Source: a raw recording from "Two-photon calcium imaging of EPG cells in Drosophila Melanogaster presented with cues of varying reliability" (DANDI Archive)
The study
The authors image EPG (head-direction, or compass) neurons in head-fixed adult Drosophila walking on an air-supported ball, with a bright stripe on a 360-degree LED panorama and/or wind as direction cues. They ask how cue reliability shapes the head-direction signal and how cues are combined and learned. EPG axons tile the glomeruli of the protocerebral bridge, each half mapping the full circle of directions.

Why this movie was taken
One of many recordings across flies and cue conditions. Here fly 34 (female, 60D05/GCaMP7f) has stripe and wind together, both in closed loop (moving with its own turns). Two-photon; GCaMP7f brightens with calcium. The bridge runs across the frame. Top: fluorescence, mean of 12 planes. Bottom: rise above each pixel's 20th percentile in this clip; leftover brain movement can show. 183 frames, 0-59.48 s, about 0.33 s apart, 3 volumes averaged per frame; in-plane motion corrected; view may be rotated or mirrored; scale not recorded. The excerpt had the most turning of three random ones. Cumulative heading (degrees): 0 at 0 s, -157 at 3 s, -415 at 4.5 s, -214 at 9 s, -34 at 13.5 s, -44 at 16.5-19.5 s, 19 at 22.5 s, about -71 at 25.5-30 s, -123 at 33 s, -35 at 36 s, -126 at 42 s, -107 at 46.5-49.5 s, -126 at 54 s, -66 at 58.5 s.

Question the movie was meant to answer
How is EPG activity distributed along the bridge over time, and does it bear any relation to the fly's turning?

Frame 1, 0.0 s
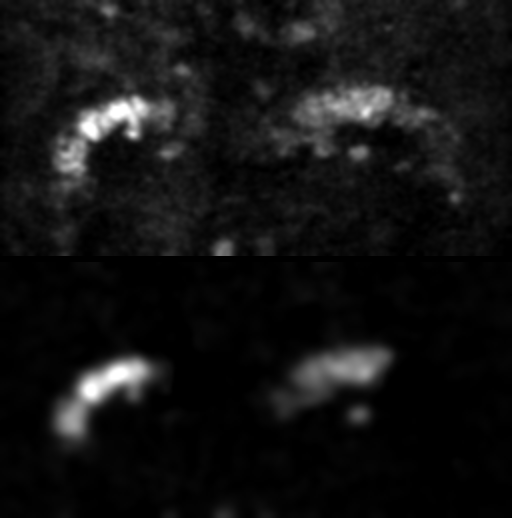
EPG neurons hold the fly's sense of heading. Each has dendrites in one wedge of the ellipsoid body and sends an axon to a glomerulus of the protocerebral bridge, so the active wedge appears here as one patch, or bump, of calcium in each half. Other work suggests that recurrent excitation and broad inhibition, partly through Δ7 neurons in the bridge, keep a single bump alive. PEN neurons shift it when the fly turns, and inhibitory ring neurons carrying visual and wind signals anchor it through plastic synapses. With stripe and wind both following the fly's own turns, the recording tests whether the bump tracks heading.

At the start the compass already holds one direction. GCaMP7f reports strong activity in the outer-to-middle glomeruli of one half and weaker activity, similarly about three glomeruli wide, in the inner-to-middle glomeruli of the other, while the midline and the second half's outer end are quiet. The bumps sit at similar places along their halves when both are read in the same direction across the bridge, rather than as mirror images, as expected for two copies of one map. The unequal brightness may reflect expression or imaging depth. The spot below the fainter half lies outside the glomeruli and may be an EPG neurite or cell body. One frame cannot show which heading this position encodes.

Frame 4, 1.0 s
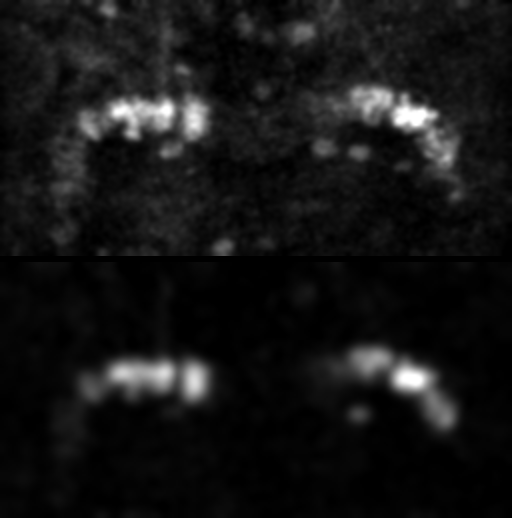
The compass bump is moving to a new heading: after holding still for the first 0.3 s, EPG activity passes from glomerulus to neighbouring glomerulus over about 0.7 s. In one half the outer glomeruli dim while those toward the midline brighten. In the other, activity leaves the inner glomeruli for the outer ones. Both copies thus shift by about two glomeruli in the same direction across the bridge, as expected for two readouts of one ring.

The neurons stay put and calcium activity is handed between them. The fly has turned to -122° by 1.5 s, so this is probably the first part of that turn. PEN neurons signalling turn velocity would push the bump, with the shifting stripe and wind correcting it, but neither input is visible here. The second half now matches the first in brightness, so expression or depth differing between whole halves no longer explains the earlier imbalance well.

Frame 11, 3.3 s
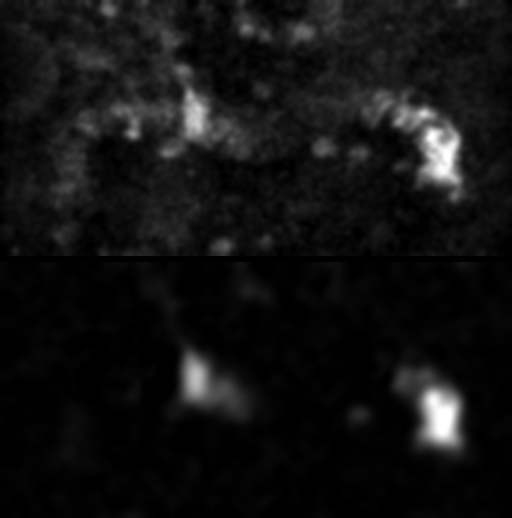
The compass bump keeps travelling the same way, but in stages. Between 1.0 and 1.6 s, EPG activity leaves the middle glomeruli of the first half and concentrates near the midline, while in the other half it moves outward. It then nearly stalls and by 2.6 s has slipped back slightly in both halves. From 2.9 to 3.3 s it advances again: the outermost active glomeruli of the second half take over, and faint activity spreads toward the midline in the first. Because both copies pause and reverse together, this is probably real ring movement, perhaps a brief counter-turn.

The heading reaches -157° at 3 s, so this direction probably corresponds to negative turning, and the renewed advance fits the start of the fast turn to -415°. The bump has also narrowed, most clearly in the first half, possibly through sharper Δ7-mediated inhibition, though the earlier breadth may partly have been slowly decaying GCaMP7f signal from glomeruli just left behind.

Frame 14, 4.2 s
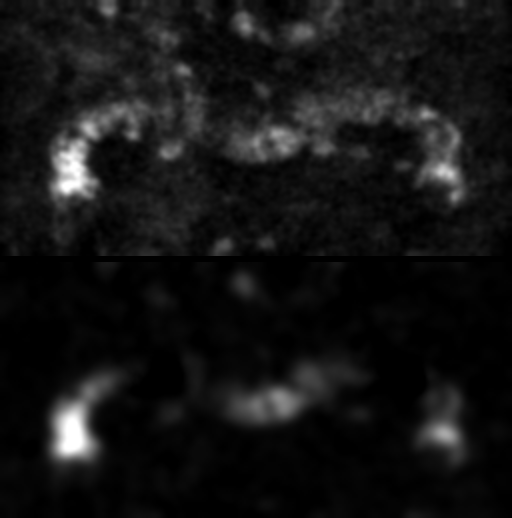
The compass bump crosses the edge of its map and re-enters each copy from the opposite end. EPG activity runs out at the outer end of the second half and at the midline end of the first. From 3.6 s it rises in the first half's outermost glomeruli, which had been quiet, and by 4.2 s it spreads from there toward the middle, and from the midline into the inner second half. Nothing has to cross the bridge: EPGs of a half's innermost and outermost glomeruli are known to have dendrites in neighbouring ellipsoid-body wedges, so this leap is one small step on the ring.

Both copies again move the same way, now without the earlier stall. This fits the fast turn, about 170°/s between 3 and 4.5 s, and strengthens the link to negative turning. The bump itself covers only about 95° in this second, so it probably trails the fly: by 4.2 s it has made about three quarters of a lap since 0 s and still lies roughly two glomeruli short of its starting place, while steady turning would have brought the heading back to about its start. The lingering outer activity in the second half is probably partly slow GCaMP7f decay.

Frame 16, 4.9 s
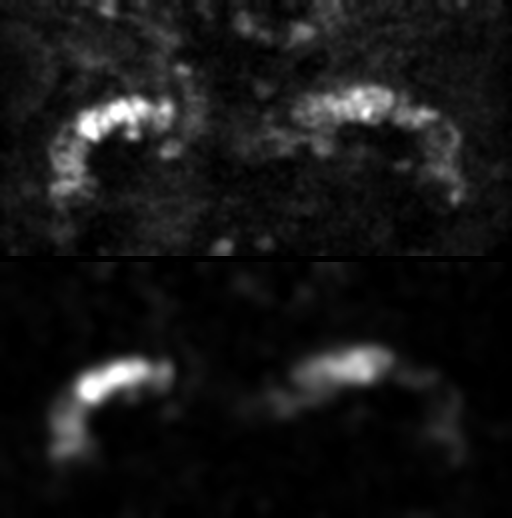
The compass bump moves further along the same path and then slows, as the fast negative turn reaches its extreme. Most of the handover happens by 4.6 s: in the first half EPG activity passes from the outermost to the middle glomeruli, and in the other it leaves the midline for the middle. By 4.9 s these groups have mainly brightened while those behind them dim, with little further advance of the peaks.

Heading reached -415° near 4.5 s, one lap plus about 55°, or just over one glomerulus at roughly 45° each. The bump has only now regained its 0 s position, its leading edge slightly beyond it, so it has made about one lap and trails the heading by roughly one glomerulus. A similar heading modulo one turn thus recruits nearly the same EPGs, as a heading code predicts, with a lag of a few tenths of a second or more at this turning speed. Neural lag and GCaMP7f's slow kinetics could both contribute.

The second half's outer end has faded without passing activity to neighbours, supporting the idea that it was largely decaying calcium signal, though Δ7-mediated inhibition may have helped silence those neurons.

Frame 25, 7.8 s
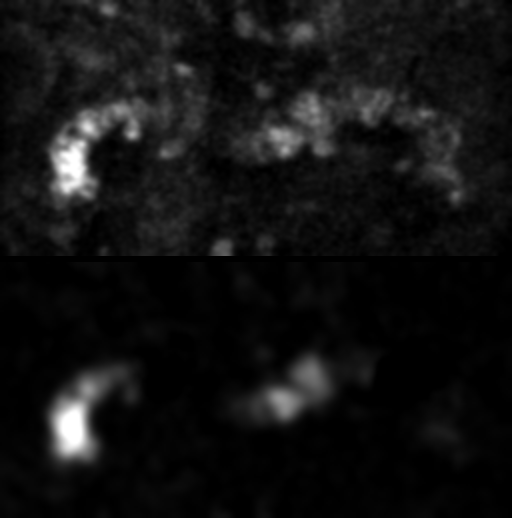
The compass bump first holds, then reverses, the first sustained backward movement in this recording. Until about 5.9 s EPG activity stays in the middle glomeruli of both halves, edging slightly further forward as the first half's outer tail fades. From 6.5 s the tail brightens again, and by 7.8 s the first half's outer glomeruli dominate while its middle ones dim. In the other half, activity moves from the middle back toward the midline.

Both copies retreat together by about two glomeruli, through places they crossed between 4.2 and 4.6 s. Heading is still -400° at 6 s and reaches -308° at 7.5 s, so hold and reversal both match the fly: the bump's return of about 90° equals the positive turn of about 92°, and it strengthens the link between turn direction and bump direction. Known PEN circuitry could drive the reversal, with PENs of the opposite half becoming the more active. The second half's bump is also dimmer, for unclear reasons.

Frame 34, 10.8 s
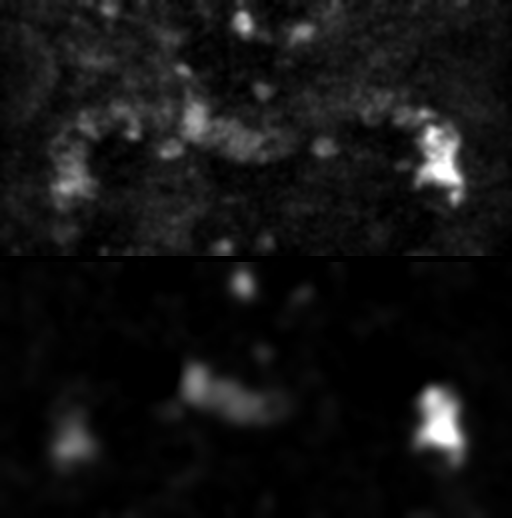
The compass bump carries on backward and crosses the map's edge in the opposite sense to its 3.6-4.2 s crossing. Until 8.8 s EPG activity in the first half stays at the outer end while the second half's bump edges toward the midline. From 9.2 to 9.8 s the second half's outermost glomeruli switch on as the first half's outer ones dim. After a pause to 10.5 s, activity spreads inward from that outer end and from the midline into the first half's inner glomeruli.

Heading passes from -308° at 7.5 s through -214° at 9 s to -166° at 10.5 s, so this fits continued positive turning, but the bump advances in steps and falls behind by about one glomerulus during the hold. It now occupies roughly the places it held near 3.6 s, during the opposite turn, so the reversible ring retraces the same sequence of EPGs.

The brighter copy has switched halves, remaining in the outer glomeruli, so brightness probably depends partly on local depth or expression. A spot outside the bridge brightens from about 9.2 s and peaks near 10.8 s. It also brightened weakly at the 3.6-4.2 s crossing, so it is possibly the cell body of an EPG tuned to this direction.

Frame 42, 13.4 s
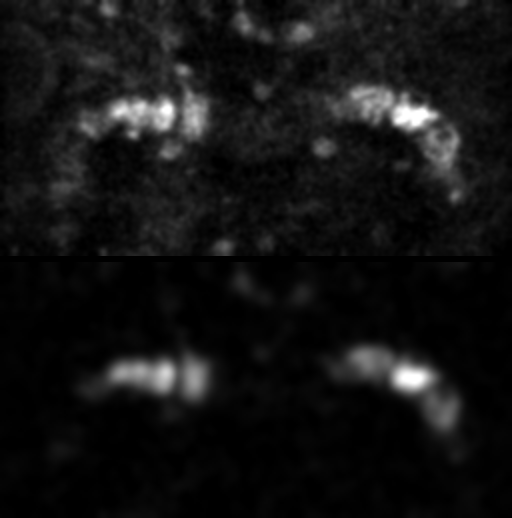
The compass bump continues its positive-direction sweep in two steps separated by a pause. By 11.8 s, EPG activity in the second half has moved from the outermost glomeruli to their inward neighbours, while in the first half it has left the midline for the inner glomeruli. Both copies then nearly hold until 13.1 s, and within the next 0.3 s both spread toward the middle of their halves. Because they pause and resume together, the ring itself probably moves in bouts, perhaps following discrete turns.

Heading rises to -95° at 12 s and -34° at 13.5 s, and the bumps now lie near where they passed soon after 1 s, short of their 0 s positions, so the map roughly survives the reversal, with the bump trailing by about one glomerulus. The bump's extra width is probably a handover, with new EPGs joining while calcium lingers in those behind.

The first half's outer remnant fades by about 12 s. The spot outside the bridge declines more slowly, losing about half its rise by 12 s and two thirds by 13.4 s, as expected if it is a direction-tuned EPG cell body, where calcium clears slowly.

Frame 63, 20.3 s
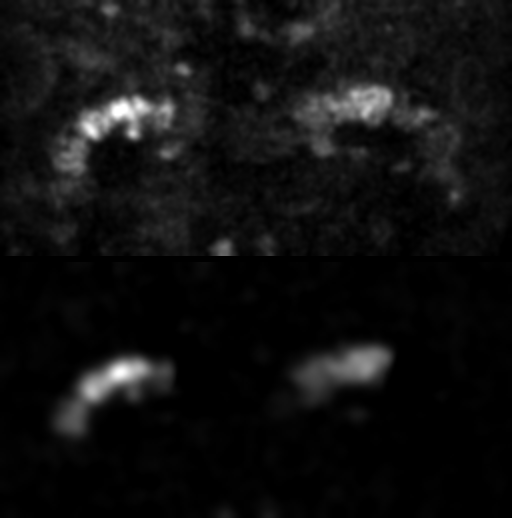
The compass bump follows a quick turn and counter-turn, then creeps away from a heading that has stopped changing. By 14.1 s EPG activity steps about one glomerulus further in the positive direction, into the middle glomeruli of both halves. By 14.7 s both copies swing back by about as much, relighting the first half's near-midline glomerulus and the second half's outward group. They hold near there to 15.7 s and return by 16.3 s. Heading goes from -34° at 13.5 s to -75° at 15 s and -44° at 16.5 s, so the ring is reporting a real small turn and its reversal.

Heading then stays at -44° to 19.5 s. The narrowed bump holds to about 18 s, but by 19.6 s it loses about a third of its strength and slides a further 30-40°, just under one glomerulus, in the positive direction: activity reaches further outward in the first half and toward the midline in the second. This is probably drift of a weakened bump. In other work EPG bump amplitude rises with rotational speed, partly through dopamine neurons (PMC9729112), so the loss of turning could explain the weakening.

The bump is now close to its 0 s position although heading is near -40°, so the map is preserved only to within about one glomerulus.

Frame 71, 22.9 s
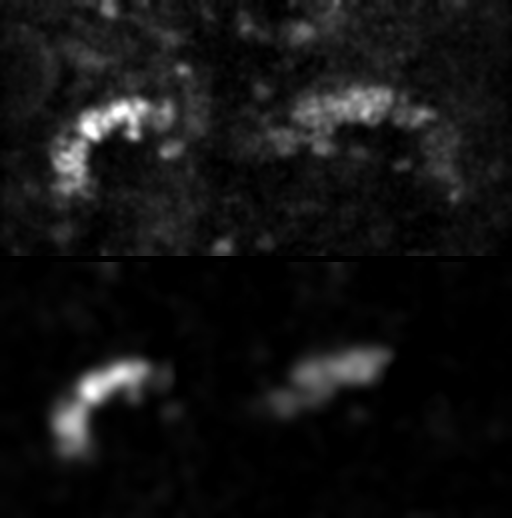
The compass bump slips briefly backward, holds, then makes a rapid positive-direction shift that starts to reverse almost at once. By 21.2 s the EPGs recruited at the first half's outer end and on the second half's midline side have fallen silent, leaving narrow bumps that stay put to 21.9 s. Heading changes only from -44° at 19.5 s to -33° at 21 s, in the other direction, so this slip is probably the end of the drift rather than a turn. Within the next 0.7 s, activity moves about one to two glomeruli, making the first half's outer glomeruli the brightest while the second half's bump spreads toward the midline. By 22.9 s the first half's peak has returned one step toward the middle.

Heading rises from -33° at 21 s to 19° at 22.5 s, just over one glomerulus, then falls to -65° by 24 s, so the jump and return probably follow a quick turn and its reversal. The broad, dimmer second-half bump probably mixes new activity with decaying GCaMP7f signal.

The bump again lies near its 0 s position at a similar heading, further supporting a stable map.

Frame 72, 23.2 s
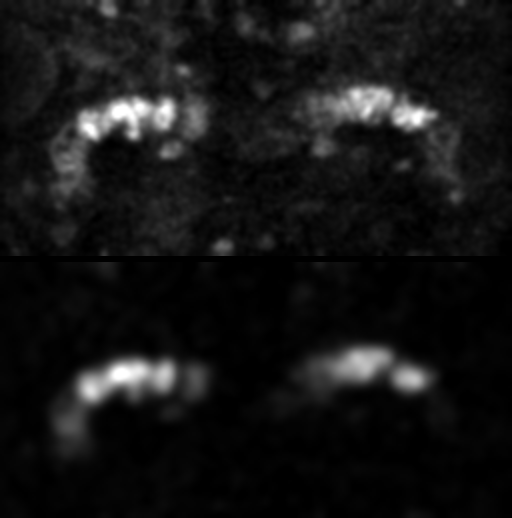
The compass bump swings quickly in the negative direction, extending the reversal that began by 22.9 s. Within one 0.33 s frame, EPG activity in the first half drops in the outermost glomeruli, strengthens in the middle and recruits the inner ones, with a weaker signal nearest the midline. In the other half the midline-side glomeruli fade while a group just outward of the middle switches on strongly. Both copies thus move about one glomerulus together.

This direction fits the heading's fall from 19° at 22.5 s to -65° at 24 s, about two glomeruli. Spread evenly, that turn would be about 55°/s, but the bump moves nearly 60° in this frame alone, so the fly probably makes much of it as a quick saccade-like turn here, with PENs pushing the bump. Its breadth may be partly movement averaged within the frame.

The outer EPGs lose about half their signal in this 0.33 s, close to GCaMP7f's own half-decay of about 0.28 s in other fly neurons (PMC10060165), so their firing probably stops almost at once. Remnants that earlier lasted a second or more therefore probably included continued weak activity, not just slow GCaMP7f decay.

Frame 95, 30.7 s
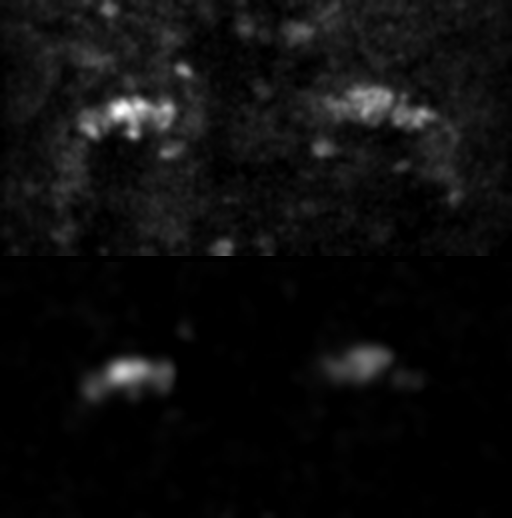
The compass holds one heading for several seconds while its bump narrows and weakens, then slips slightly. By 25.8 s the EPGs at both flanks of the first half's bump have largely faded, but its peak stays in the middle glomeruli, and the second half's bump also stays in place. This steadiness fits a heading between -65° at 24 s and -71° at 30 s. The bump was already here by about 23.9 s, so the preceding turn was probably quick, as suggested.

Activity then declines in both halves, to about half its strength by 30 s. In other work, EPG bumps are weaker when flies turn less, partly because dopamine neurons fall quiet (PMC9729112). The fly has almost stopped turning here, so reduced movement drive is a plausible cause, though forward walking speed is not given.

Between 28.1 and 29.4 s, the second half's outward group nearly falls silent, while the first half's inner group dims and its outer flank recovers slightly. Both copies thus shift by less than one glomerulus in the positive direction. Heading reads -71° or -72° throughout, so this is probably drift of the weakened bump rather than a turn.

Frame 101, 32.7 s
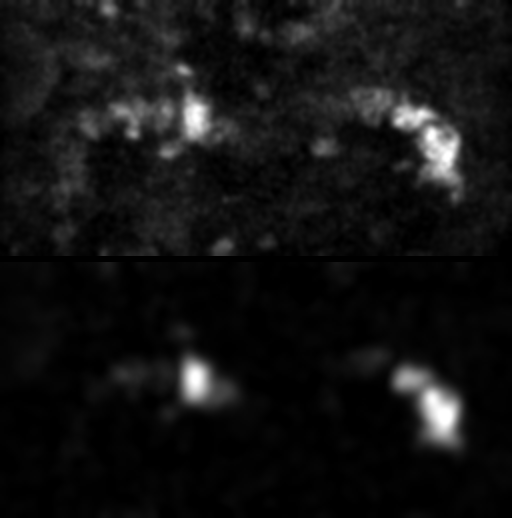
The compass bump first creeps on, then makes a rapid, strong shift in the negative direction. Until 31.7 s both copies stay nearly in place, with only a faint spread in the positive direction. By 32.0 s EPGs ahead of the bump begin to light up, toward the midline in the first half and outward in the second. By 32.4 s the first half's near-midline glomerulus and the second half's outer glomeruli dominate, and by 32.7 s the old groups have almost faded.

The bump moves about three glomeruli within about 1 s, passing through neighbours rather than re-forming at a distant site. Heading falls only from -77° at 31.5 s to -123° at 33 s, about one glomerulus. The bump had strayed in the positive direction while heading was steady, so much of the jump is probably realignment as the fly starts to turn, with ring-neuron input pulling the bump back to the cues; an unlisted larger turn or an overshoot is less needed. Its place resembles that near 3 s, at -157°.

The bump also brightens sharply as it moves, which supports the idea that its earlier weakness reflected low movement drive. PEN input during a fast turn probably supplies part of the extra excitation, while Δ7-mediated inhibition helps silence the old position.

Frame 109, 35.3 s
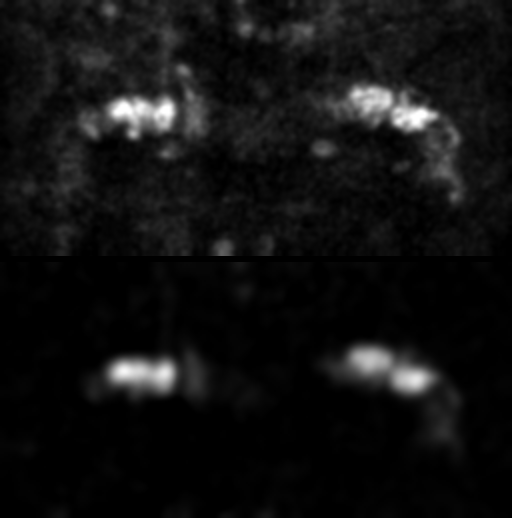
The compass bump edges further in the negative direction, turns around near 34.0 s, then sweeps back quickly in the positive direction. Until 34.0 s, EPG activity in the second half gathers in the outermost glomeruli, while in the first it spreads faintly toward the midline. By 34.3 s both copies have retraced this step, and by 35.0 s the middle glomeruli lead again or share the lead in both halves, with only weak activity left behind; by 35.3 s they shift slightly more.

The return covers about two glomeruli, matching the heading's rise from -123° at 33 s through -78° at 34.5 s toward -35° at 36 s. It restores roughly the position of 25-28 s, when heading was about -71°, so the map again survives a reversal. The extreme comes about 1 s after the -123° reading, and the bump is still far out when heading is already back at -78°, so it probably lags or overshoots, unless the fly turned further and back between readings.

At the extreme, the first half dims while the second stays bright, so brightness again seems to depend on which glomeruli are active, beyond any overall drive.

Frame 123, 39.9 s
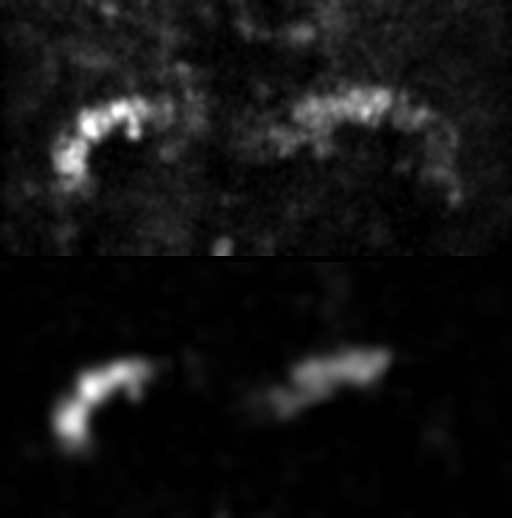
The compass bump follows the fly through a turn and back, then moves well past its earlier place in the positive direction. By 35.9 s EPG activity settles in the middle glomeruli of both halves and stays there to 36.9 s, fitting the -35° heading at 36 s. By 37.6 s both copies have stepped just over one glomerulus in the negative direction, lighting the first half's near-midline glomerulus and the second half's outer ones, and they hold to 38.2 s. By 39.2 s they have returned. Within the next 0.7 s activity reaches the first half's outer end and spreads toward the midline in the second.

Heading goes to -96° at 37.5 s and back to -29° at 39 s, so the step of about 60° and its return match a real turn and reversal closely, the return reaching the bump about 0.3 s later. The final excursion carries the bump about 60-70° beyond the place that fits -29°, and heading is -97° at 40.5 s. The bump now resembles its places at 0 and about 22.6 s, so the fly probably turned on to near 0-20° for a moment after 39 s, though an overshoot is possible. The second half again dims here, as before at this position, supporting glomerulus-dependent brightness.

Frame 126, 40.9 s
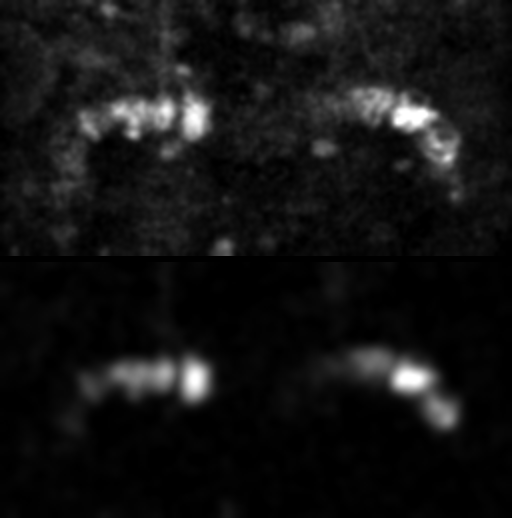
The compass bump reverses and runs about two to three glomeruli in the negative direction within 1 s, undoing the positive excursion. At 40.2 s EPG activity is already leaving the first half's outer end and the second half's midline side for the middle. By 40.5 s the active group in each half spans old and new glomeruli, and by 40.9 s the first half's near-midline glomerulus and the second half's outward group dominate, with the outermost EPGs rising. Activity passes through the neighbours, so the ring rotates rather than jumping.

Heading falls from -29° at 39 s to -97° at 40.5 s, so this is a real negative turn, and the bump reaches the matching place about 0.3 s after the fly: it now lies close to where it was near 37.6 s, when heading was also about -96°. PEN input probably pushes the bump at more than 100°/s. The activity trailing in the middle glomeruli probably mixes slow GCaMP7f decay with weak firing. The second half's recovery again fits glomerulus-dependent brightness.

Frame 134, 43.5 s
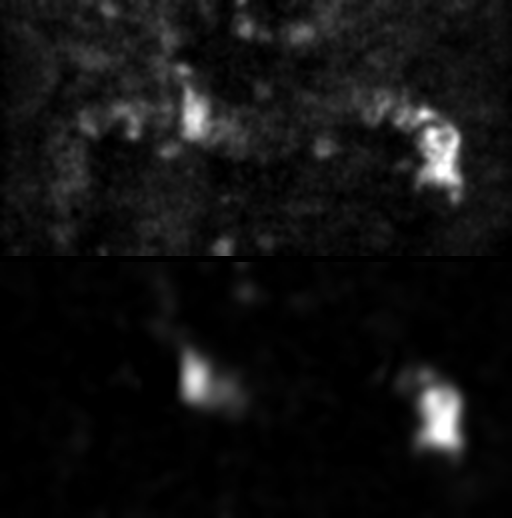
The compass bump finishes its negative swing, narrows, then creeps further the same way. It moves little from 40.9 to 41.2 s while the trailing activity weakens. By 41.8 s EPGs in the second half's outer glomeruli lead, while the first half's middle glomeruli fall almost silent, leaving its near-midline glomerulus and a faint neighbour toward the midline. After a slight slip back at 42.5 s, both copies edge on by 43.5 s.

Heading goes from -97° at 40.5 s to -126° at 42 s, so the swing of about one glomerulus follows continued negative turning, and the bump lies near where it was around 33-34 s, after the -123° reading: the map again returns to a similar place. The late advance, about half a glomerulus, does not fit, since heading rises slightly to -116° at 43.5 s. It may be a brief turn between readings or drift.

The loss of trailing activity probably combines GCaMP7f decay with Δ7-mediated inhibition. The first half's weak response nearest the midline again suggests glomerulus-dependent brightness.

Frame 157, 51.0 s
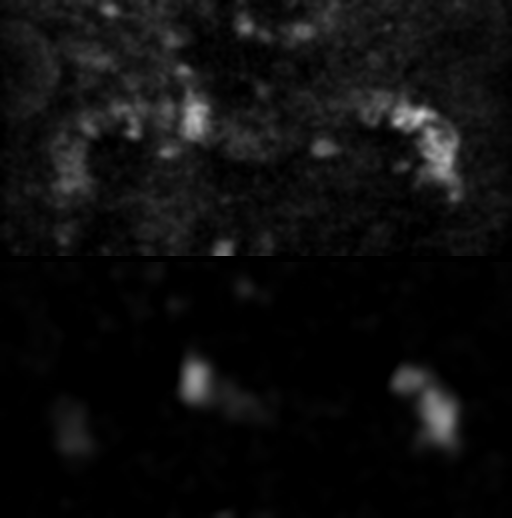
The compass bump weakens and strays in the negative direction while heading stays flat, the clearest mismatch so far. By 44.1 s EPG activity has first stepped back almost one glomerulus in the positive direction, as heading moves from -116° at 43.5 s to -106° at 45 s. It then holds to 46.4 s while losing about a quarter of its strength. Within the next 0.3 s both copies dim further and move the other way, in steps. At 48.4 s the first half's outermost EPGs lead, with activity around the midline and in the second half's outermost glomeruli: one broad bump straddling the map's edge. By 51.0 s it has mostly returned and partly brightened.

Heading reads -107° at 46.5, 48 and 49.5 s, so the fly is hardly turning, and this shift of about 100°, or two glomeruli, is almost certainly drift: an unseen turn would have to return to the same degree at each reading. Low movement drive may have weakened the bump and loosened its anchoring, although stripe and wind are still present. The return comes as the heading begins to change again, to -116° at 51 s, so ring-neuron input and renewed movement could together have pulled the bump back.

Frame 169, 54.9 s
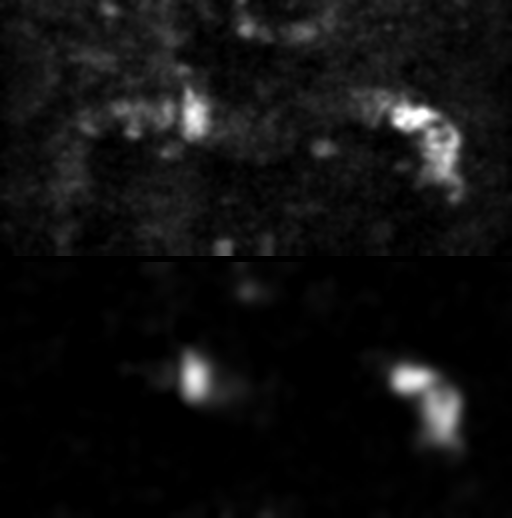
The compass finishes recovering from its negative excursion and regains a strong, compact bump. By 52.9 s the first half's outermost EPGs have fallen silent and the signal around the midline has faded, while its near-midline glomerulus and the second half's two outward groups have brightened. The bump thus settles back by less than one glomerulus in the positive direction and nearly holds to 53.6 s, near its place around 45 s, when heading was close to -107°; heading now reads -111° at 52.5 s. This return supports the idea of temporary drift corrected by cues. Stronger drive from renewed movement, with recurrent excitation and Δ7-mediated inhibition, could explain the brighter, narrower bump.

Near 54.3 s both copies make a brief negative step of about half a glomerulus: in the second half activity concentrates in the outer group, and in the first it spreads to the midline. By 54.9 s they have returned. Heading falls from -111° at 52.5 s to -126° at 54 s and then rises to -66° at 55.5 s, so this step follows a small turn, and the return is probably the start of the large reversal.

